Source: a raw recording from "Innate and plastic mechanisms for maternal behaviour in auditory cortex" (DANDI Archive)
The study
Isolated mouse pups emit ultrasonic distress calls, and virgin females can come to retrieve pups while co-housed with a mother and litter. The authors image excitatory or inhibitory neurons in the auditory cortex of female mice during tones, pup calls and calls morphed in tempo, to ask how innate mechanisms, experience and oxytocin contribute to call sensitivity.

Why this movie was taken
It is one of many recordings made at baseline and at stages of co-housing, to compare responses across intervals between syllables. It shows mouse NV33 (C57BL/6), a pup-naive virgin female before co-housing. Two-photon imaging in vivo; the single grey panel is a calcium indicator (type not recorded) in inhibitory neurons, brighter as calcium rises with firing. Morphed calls were played, apparently based on call j1a (from the session name), but sound times are not stored, so no change can be tied to a sound. The clip is 58.11 s of a longer recording, about 0.26 s per frame. A 7-frame (1.8 s) running mean and spatial smoothing blur fast events; remaining fine flicker is photon noise. Motion and bleaching are uncorrected; scale and orientation are unknown. It was not chosen for its content and may be uneventful.

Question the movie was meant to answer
Do inhibitory neurons in a naive female's auditory cortex change their calcium signal while tempo-morphed pup calls are played, and if so, which cells and how?

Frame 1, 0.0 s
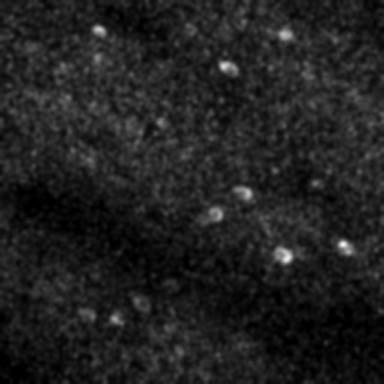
The inhibitory neurons of this naive female's auditory cortex are a sparse population among unlabelled excitatory cells, and about a dozen of their cell bodies stand out here. In mouse cortex generally, GABA-releasing interneurons are a minority: parvalbumin cells fire fast and limit spike timing, while somatostatin and VIP cells regulate dendrites and other interneurons. Which subtypes these are cannot be told. When such a cell fires, voltage-gated channels admit calcium, the indicator brightens, and pumps then clear the calcium over hundreds of milliseconds or longer.

Several somata, including one of the neighbouring pair near the centre, form rings around a dim core, as expected when the indicator fills cytoplasm but is kept out of the nucleus, a sign of healthy cells. The diffuse haze between them is probably neuropil, the axons and dendrites of labelled cells, and the broad dark bands are probably shadows of overlying blood vessels.

The experiment asks whether changing the tempo of pup calls alters this inhibition before the female has lived with pups. This frame gives only a starting level: brighter cells may hold more calcium, express more indicator or lie better in focus, so activity must be judged by each cell's change over time.

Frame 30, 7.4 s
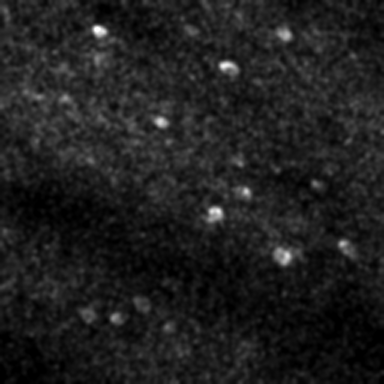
One inhibitory neuron became active while most of its labelled neighbours changed less. This small, isolated soma, in the hazy neuropil away from the central pair, was barely above background until about 1.3 s. It rose roughly 3.5-fold by 3.6 s, sagged near 4.6 s, recovered to the same peak by about 6.5 s and was still well above its start at 7.4 s. The second peak shows that it fired again before its calcium had cleared, so slow clearance or a slow indicator cannot alone explain the long elevation.

Other cells took different courses. The far upper-left cell gained about 60% between 5 and 7.2 s, during the isolated neuron's second peak. In the central pair, the ring-shaped cell was brightest near the end, while its partner peaked near 4 s and then lost half its signal, as did the cell nearest the right edge. The labelled tissue held its position within the plane throughout. Such mixed timing therefore fits partly separate inputs to each interneuron, although a small change in depth could contribute to the partner's loss, since its outline also shrank. Whether a call triggered any of this cannot be told.

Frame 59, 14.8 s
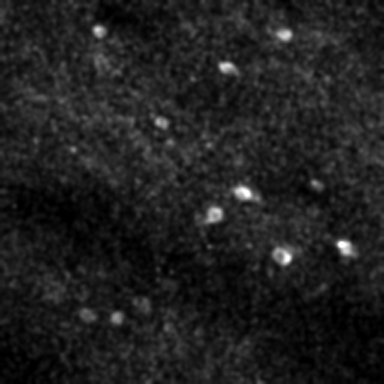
Inhibitory neurons went through a quiet spell and then gained calcium widely from about 11.5 s. The isolated soma dimmed sharply by 8.7 s and was nearly back to its starting level at 10 s, then began a second, weaker episode near 11.7 s that peaked at 13.8 s, regaining well over half of its first rise, before easing by 14.8 s. Its upper-central, upper-right and far upper-left neighbours, both cells of the central pair and the neuropil haze also rose between about 11.5 and 13.5 s. That suggests a shared input, such as common excitation or a change in arousal, though the movie does not show its source.

Superimposed on this, cells kept their own timing. The ring cell's partner rose first, from 8.7 s, and stayed high to 14.8 s, while the cell nearest the right edge rose from about 11.5 s. The far upper-left cell stayed below its level at 7.4 s. The central ring cell dipped until about 10.5 s and then rose with its partner, so the pair gives no sign of inhibiting each other. The tissue did not slide, which favours calcium over displacement, although the partner's fuller outline and the short extension beside it, probably a proximal dendrite, allow some change in depth.

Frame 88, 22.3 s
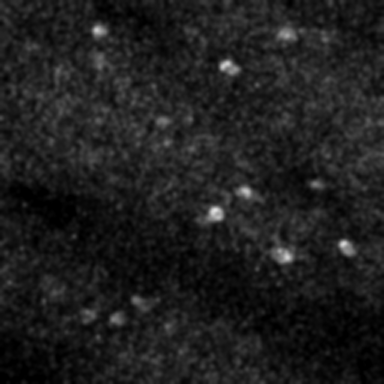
The isolated inhibitory neuron fired a third time, in its strongest episode so far, and it was not alone. Its soma rose about 2.4-fold between 14.8 and 16.6 s, was still strong at 17.4 s and fell back by 19.7 s. The far upper-left cell gained about 70% over the same two seconds and stayed high for longer, the upper-central and upper-right cells rose more modestly, and the neuropil haze brightened by about a fifth. The tissue held its position, so these cells probably shared an input that drove the isolated neuron hardest. Recruitment was selective, because the central ring cell's partner was already losing calcium from about 15.4 s and the cell nearest the right edge dimmed too. The isolated neuron's decline over about 3 s probably combines tapering firing with calcium clearance. Repeated episodes show that it can be recruited again and again, but not that calls recruit it.

Only from about 22.0 s did the labelled somata begin to slide together. By 22.3 s the upper-central soma was two-lobed, the upper-right one had blurred, and the ring cell's dim core had filled in. Calcium alone would not reshape somata this way, so the brain was probably shifting in depth, and the dimming in these last moments should not be read as silencing.

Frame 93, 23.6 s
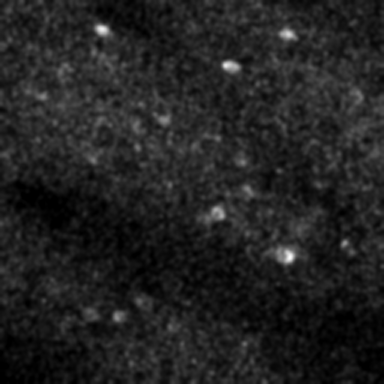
The brain tissue is still moving through the imaging plane, so most of the change here is probably displacement rather than inhibitory firing. Nearly all the labelled somata slid slightly in the same direction and changed outline together: the upper-central cell went from two lobes to one oval, the upper-right cell sharpened, and the central ring cell regained its dim nuclear core. A faint new ring, probably another soma, appeared in the neuropil toward the upper right. Breathing, a body movement or a slow drift could do this; the running mean would smear even a sudden shift into this gradual change.

The cell nearest the right edge and the ring cell's partner lost most of their signal, but the edge cell also broke into small fragments, which fits an optical section leaving the soma better than calcium clearance. The soma below the central pair brightened mainly along one side. Firing could contribute, but a cut through different cytoplasm explains it equally well. No cell shows a clear calcium response here.

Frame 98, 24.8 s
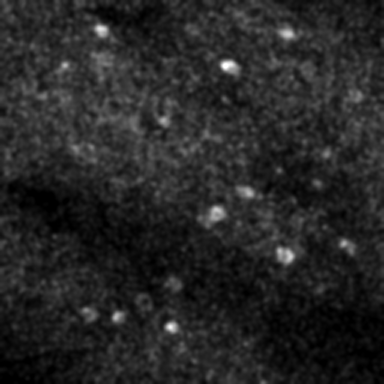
The brain tissue is probably moving back toward its earlier depth, so some inhibitory neurons are coming back into the optical section while others may also be gaining calcium. Labelled somata separated by a vessel shadow reappear over the same second. The ring cell's partner fills out from a small fragment into an oval, and the cell nearest the right edge, dimmest near 24.1 s, regains a two-part body. Below the vessel shadow, two faint somata resolve as rings around dim nuclei. Meanwhile a faint soma just above the partner fades out, and the soma below the central pair loses its one-sided brightness. Calcium entry could brighten cells, but would not redraw outlines and swap somata like this.

The return of the partner and edge cell supports the earlier reading that displacement, not silencing, dimmed them.

A compact soma in the lower neuropil gains most, and refocusing is less likely to be its whole story. It climbs from near background at 23.6 s, slightly ahead of the edge cell, to well above any level it reached during the first 20 s, when the tissue lay still. The upper-central cell and the neuropil haze also brighten, so firing shared by several cells probably adds to the reappearance. Nothing ties it to a call.

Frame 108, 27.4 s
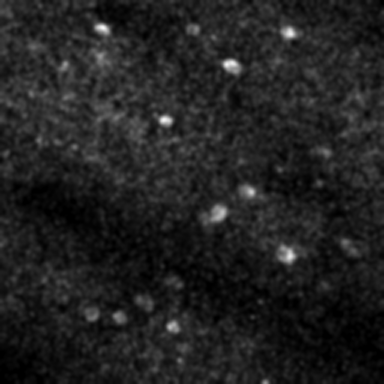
Several inhibitory neurons and the neuropil haze peaked together near 25.6-26.1 s, probably through shared firing, and the isolated neuron followed with a fourth episode. By 25.6 s the neuropil again resembled that of the still opening period. The upper-central cell, the compact soma in the lower neuropil and a soma at the edge of the vessel shadow nevertheless rose above anything they had shown then. The isolated soma climbed from about 25.1 s, peaked near 26.6-26.9 s and had begun to dim by 27.4 s. Its peak came as the haze and upper-central cell were already falling, so a shared gain in signal does not explain all of it, although its outline also became fuller. Its episodes began about 10, 3 and 10 s apart, which suggests intermittent input rather than a steady rhythm.

The recovered depth was not exact, and the brain drifted again toward the end. A faint soma near the upper edge emerged and faded, the central ring cell's dim nuclear core filled in, and the cell nearest the right edge shrank to an elongated remnant. The compact soma kept only part of its gain at 27.4 s; its firing may have eased, or it may have begun to leave the optical section.

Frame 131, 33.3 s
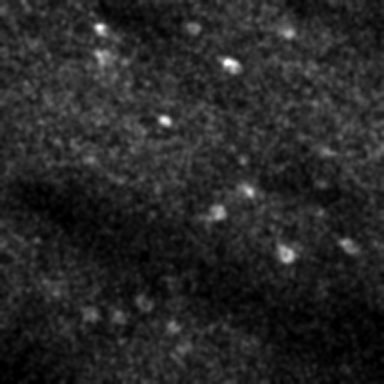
The isolated inhibitory neuron ended its fourth episode and was probably starting a fifth, while the far upper-left cell passed through an episode of its own. The isolated soma lost most of its calcium signal by 28.4 s, stayed weak and irregular through 31.2 s, was still dim at 32.3 s and then brightened sharply by 33.3 s. The fast fall again suggests that its calcium clears quickly once firing eases. The new rise is weaker evidence of firing than the earliest ones, because the ring cell's partner and the faint soma near the upper edge also gained signal in that last second, so refocusing may contribute.

The far upper-left cell rose by about 80% from 28.7 to 30.7 s and then declined over the next two seconds. It reached the level of its two earlier rises, which came when the tissue was still, so firing is plausible. The upper-central cell was brightest earlier, around 29.4-30.2 s, so the two did not rise in step.

Elsewhere, displacement in depth probably dominates. From about 31 s the upper-right soma faded to a blur while the cell nearest the right edge re-formed and a diffuse soma below the far upper-left cell emerged. The soma below the central pair again showed a ring around its dim nucleus.

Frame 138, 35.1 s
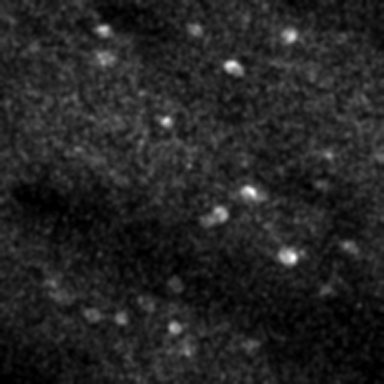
The fifth firing episode of the isolated inhibitory neuron was probably fading. Its soma stayed strong from 33.3 to about 34.3 s, then lost much of its calcium signal by 35.1 s while remaining visible. Its rise began about 8 s after the fourth, and earlier gaps were near 10 and 3 s, so these episodes look irregular rather than rhythmic. The late fall ran against gains in several other cells, which rules out a general loss of signal. It does not exclude this soma leaving focus.

Displacement in depth probably explains much of those gains. Somata shifted in the same direction as the upper-right cell sharpened, the ring cell's partner broadened, and the soma below the central pair filled in its dim nuclear core. Beside the ring cell, a faint extension became a rounded lobe, perhaps a second soma. From 34.3 s another faint soma emerged at the edge of the vessel shadow. Firing may add to the partner's brightening, but cannot be separated from this movement.

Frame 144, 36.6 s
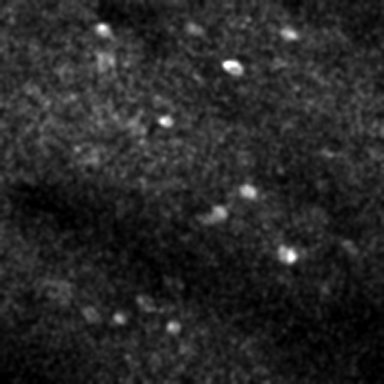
The neuropil around the isolated inhibitory neuron brightened together with several somata, probably through shared calcium entry into labelled cells and their fine axons and dendrites. The haze rose by about a fifth from 35.6 s. Its fine texture changed no more than during the still opening period, so a wholly new plane of section is unlikely to be the cause.

The isolated soma dimmed further until 35.3-35.8 s, then regained strong signal by 36.4-36.6 s, probably in a sixth episode. It began only about 3 s after the previous one, a gap also seen early in the clip. The upper-central and far upper-left cells gained signal over the same second. The isolated neuron had also risen with the haze while the tissue lay still near 13 and 16 s, so a common input is a reasonable explanation here too, although its soma widened and focus may add.

Some movement continued and affects other cells: the lobe beside the central ring cell thinned back to an extension, the upper-right soma flattened, and the soma below the central pair became two-part. The cell nearest the right edge and the faint soma at the vessel shadow faded, so their dimming should not be read as silencing.

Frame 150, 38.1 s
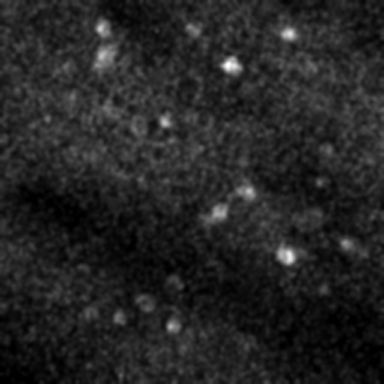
The brain is probably shifting in depth again, bringing different inhibitory neurons into the optical section. From about 37.4 s, the cell nearest the right edge re-formed from its elongated remnant, two faint somata below the vessel shadow resolved as rings, and another ring appeared beside the isolated neuron. These dim rings probably mark labelled cells with low calcium or weak indicator expression, their nuclei free of indicator. The upper-central cell and the central ring cell's partner changed outline over the same period, which firing would not do.

The neuropil haze peaked near 37 s and then faded. Easing of shared calcium probably started the fall, and displacement may have added to it as the haze's texture departed from its earlier pattern. The isolated soma stayed strong until about 37.4 s, then dimmed and narrowed alongside this fading, so the end of its sixth episode cannot be timed by calcium alone. The far upper-left cell also dimmed. The diffuse soma below it brightened against this trend; firing is possible, but its changed outline makes refocusing equally plausible.

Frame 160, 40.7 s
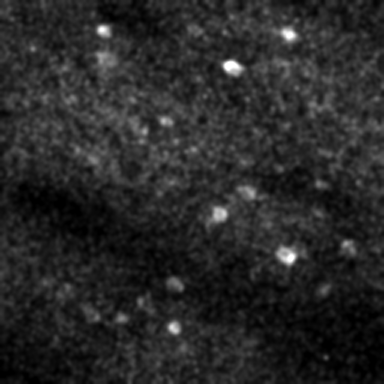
The isolated inhibitory neuron lost most of its remaining calcium signal between 38.1 and about 38.9 s, probably as its firing eased. The faint ring beside it and the upper-central cell changed little during that fall, but the ring cell's partner dimmed too, so leaving focus remains possible. The isolated soma regained only a weak, narrow signal by 40.7 s.

Brain displacement dominates much of the interval. The diffuse soma below the far upper-left cell was at its brightest near 39.3 s and then faded, as did a ring below the vessel shadow. Somata slid in a common direction, the soma below the central pair opened into a ring around its dim nucleus, and the partner returned with a hollow outline. By 40.7 s the neuropil again resembled that of the still opening period, so the tissue had probably come back close to its first depth.

As it returned, the upper-central, upper-right and far upper-left cells gained signal with the neuropil haze, as did the compact soma in the lower neuropil and one at the vessel shadow. The upper-central cell, the compact soma and the one at the vessel shadow rose above any level they had shown at that depth. Shared firing is therefore probable in those cells, with refocusing adding to the rise.

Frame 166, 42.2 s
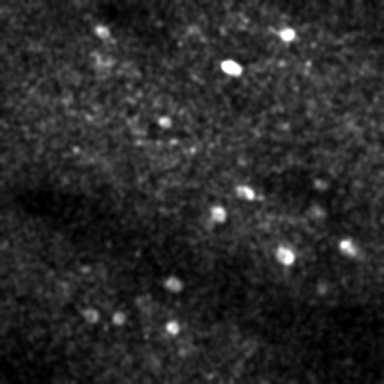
Many inhibitory neurons gained calcium together, in the broadest activation of the clip so far. By 42.2 s the upper-central and upper-right cells, the compact soma in the lower neuropil, a faint soma at the edge of the vessel shadow and the soma below the central pair were all brighter than at any earlier time. The upper-central cell stood at more than 1.5 times its highest level in the first 20 s, and the compact soma and the one at the vessel shadow at more than twice theirs. The neuropil texture and the outlines of the ring cell's partner and the edge cell matched those of that still period, so a better optical section does not explain the excess. A common drive, perhaps from sound, arousal or the movement that preceded it, could recruit so many interneurons within about two seconds; the movie cannot say which.

The partner brightened mainly from 41.0 to 41.7 s, with a small bead beyond it, probably a dendrite, and the edge cell rose later, mostly after 41.5 s. Both had been out of focus, so much of their gain is a return to the section.

The isolated neuron strengthened too, in a weaker seventh episode, while the far upper-left cell hardly changed. The recruitment was therefore broad but not complete.

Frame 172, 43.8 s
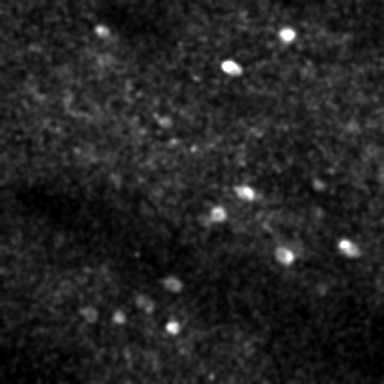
Most of the inhibitory neurons that had just become active held high calcium, which fits sustained firing. The upper-right cell, the compact soma and the ring cell's partner stayed on a plateau, the cell nearest the right edge rose a little further, and the upper-central cell declined only slowly from its peak near 42.5 s. The brain was now almost still: somata barely slid, and the fine texture of the neuropil was the most constant of the whole clip to this point. The plateau therefore reports calcium far better than the changes seen while the tissue was moving. The soma below the central pair did lose signal and regained its dim nuclear core, so cells were leaving the shared state at different rates.

The isolated neuron was among the first to leave. It dimmed steadily from 42.2 s and was only a faint patch by 43.5-43.8 s, probably because a brief bout of firing eased. Its neighbours stayed bright, so a general loss of signal does not explain the fall, and in such still tissue drifting out of focus is less likely. The gradual decline suits calcium clearance after firing, with the running mean stretching it. The neuropil haze faded as well, so input to the fine processes was probably easing before the somata recovered.

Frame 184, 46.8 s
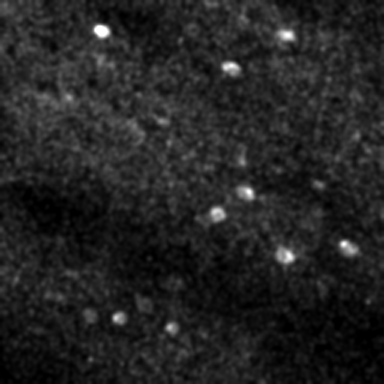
The shared activation ended cell by cell, and as it ended the far upper-left inhibitory neuron began its own strong episode. The upper-central cell had been declining slowly. The upper-right cell, the compact soma and the soma at the vessel shadow held their signal until about 45 s and then fell together, the last losing most of it by 46.8 s. The falls were large while the tissue hardly slid, so easing firing and calcium clearance probably explain most of them, although the upper-right soma also flattened and a late change in depth may add.

The far upper-left soma stayed fairly dim until about 45.5 s, then roughly doubled by 46.8 s. It had taken little part in the shared activation and rose while those cells dimmed, so neither a general signal gain nor the same drive explains it. The neuropil haze rose modestly with it, which suggests that other processes were active too. Its outline became fuller, so refocusing may contribute.

The central ring cell peaked late, near 45.6 s, with a thin extension, probably a proximal dendrite, then both faded. A diffuse ring emerged beside the isolated neuron from about 44.8 s. The isolated neuron stayed weak throughout, with no new episode.

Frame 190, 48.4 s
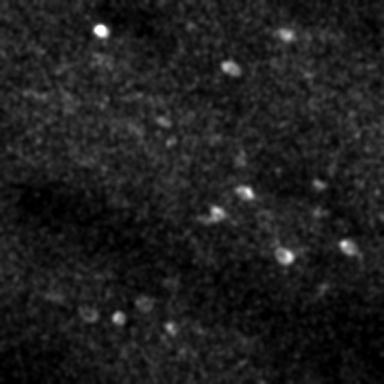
The far upper-left inhibitory neuron kept its high calcium signal, which fits continued firing after its climb. Its soma stayed bright and compact through 48.4 s while the surrounding neuropil haze faded from about 47.4 s and the upper-central and upper-right cells dimmed, so a general gain in signal does not explain it. A favourable optical section could still contribute.

The fading haze could mean less calcium in fine axons and dendrites, but the brain probably shifted in depth again. A bright spot in the haze, perhaps a process, spread into a streak by 47.6-47.9 s, and the diffuse ring beside the isolated neuron dissolved. Meanwhile two faint somata below the vessel shadow and the soma below the central pair showed clearer rings around dim nuclei, and the central ring cell's extension, probably a dendrite, reappeared. Firing would not redraw these outlines.

The isolated neuron filled out slightly but stayed weak, with no convincing new episode.

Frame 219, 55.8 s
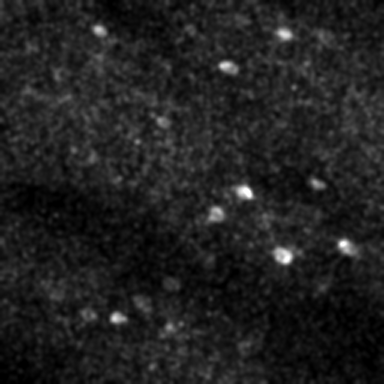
The far upper-left inhibitory neuron lost calcium, probably as its firing eased, while other cells slowly took up activity. Its soma had dimmed clearly by 49.7 s, held a middle level to about 52 s and then sank to its resting level, while the upper-right and upper-central cells instead brightened. That rules out a general loss of signal, although its soma also narrowed.

The upper-right cell gained signal mainly between 49.7 and 51.2 s, and the upper-central cell peaked near 52.7 s and then declined. The central ring cell's partner climbed from about 49.7 s and stayed high from 52.7 s. The soma below the central pair rose later, mostly from 52 s, and one of the small somata below the vessel shadow climbed steadily from about 53 s. From about 50.7 s the neuropil texture stayed constant and close to that of the still opening period, with only a slow sideways drift. This staggered timing is therefore more likely to be separate firing than displacement. Some refocusing remains possible: the ring cell lost its extension by 54.5 s, and a faint soma re-emerged at the vessel shadow by 50.9 s.

The isolated neuron nearly vanished at 49.7 s and recovered modestly to 52.7 s, without a strong episode like its early ones. Its irregular activity thus did not continue at a steady rate.

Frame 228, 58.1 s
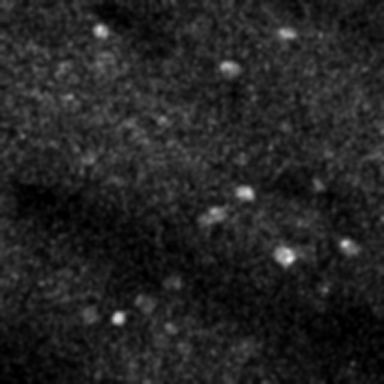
Most inhibitory neurons dimmed as the clip ended, but one kept gaining calcium. The small soma below the vessel shadow that had been climbing reached its highest level of the clip near 57.3 s, nearly twice that at 49.7 s, before dropping in the last half second. Its neighbours were falling meanwhile and the tissue lay almost still until about 57 s, so it was probably firing.

The upper-right, upper-central and central ring cells declined from 55.8 s, which easing firing could explain. From about 57.2 s somata slid slightly in the same direction as the upper-right cell flattened, the upper-central cell broadened, and the extension beside the ring cell returned as a lobe. The ring cell's partner and the small soma dimmed mainly then, so the brain probably shifted and this last dimming should not be read as cells falling silent. The isolated neuron shrank to a faint spot, without a new episode.

Over the whole clip, the best evidence of firing comes from still tissue: the isolated neuron's first three episodes, the second and third with its neighbours and the haze rising too, and the broad activation held at 42-45 s. Without sound times, none of this shows that this naive female's inhibitory neurons responded to call tempo.

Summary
Auditory cortical inhibitory neurons restrain and time the activity of surrounding excitatory cells; firing admits calcium, which brightens the indicator until pumps clear it. Here they form a sparse, unevenly active population. Until about 22 s the brain lay still. One isolated neuron rose from about 1.5 to 3.6 s, peaked again near 6.5 s and fell by 8.7 s. It rose more weakly at 11.7-13.8 s and most strongly at 15-16.6 s, falling by 19.7 s. In the last two episodes several neighbours and the neuropil haze rose with it. Later rises near 26.6, 33.8, 37 and 42 s are less certain, because its outline often changed too. Bouts of brain displacement (22-24 s, about 27-33 s and 38-40 s) made the central ring cell's partner and the edge cell nearly vanish and return. As the tissue came back to its first depth near 41 s, many cells gained calcium together, held it to about 45 s and then lost it one by one. The far upper-left cell fired strongly from about 45.8 to 48.4 s, and a small soma below the vessel shadow climbed from about 53 to 57.3 s. Displacement contributed to the dimming in the last second.

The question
The movie answers it partly. Calcium does change in inhibitory neurons during the recording, both in single cells and in groups. The isolated neuron shows single-cell episodes best. The broadest change is at 41-46 s, when the upper-central and upper-right cells, the compact soma in the lower neuropil and a soma at the vessel shadow rose to about 1.4 to 3 times their highest levels in the still opening period, at a closely matching depth. The far upper-left cell joined little and rose afterwards. Changes at 22-24 s, 31-33 s, 38-40 s and after 57.2 s cannot be separated from movement in depth. Without sound times, no change can be assigned to a call, a tempo or spontaneous firing, so tempo sensitivity is not addressed. Motion-corrected traces aligned to sound times would be needed.

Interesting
1. The isolated neuron tends to rise with the neuropil haze (correlation 0.68 in the still first 22 s). The same cell does so in two other recordings of this mouse, with little movement (0.41 and 0.49). It may follow a shared input rather than act alone, although its first rise came without the haze. Confidence is moderate. Record it in silence and with repeated calls, with pupil size tracked.

2. The activation at 41-46 s recruited most of the labelled cells but hardly the far upper-left one, which rose as the others fell. This could mean different interneuron subtypes or inputs, or inhibition of that cell by the others. Confidence is fairly high that calcium rose, low for the cause. Identify subtypes, and test whether the order repeats.

3. Two large displacements, at 22-24 s and 38-40 s, were each followed within about 2-3 s by a joint rise of the upper-central cell, the compact soma and the haze. The animal may have moved; in other studies, movement and arousal alter auditory cortical activity, including that of inhibitory neurons (PMC6751373, PMC10216262), so artefact and physiology may coincide. Confidence is high for displacement, low for its cause, since there are only two examples. Film the face and body, and add a calcium-independent label.

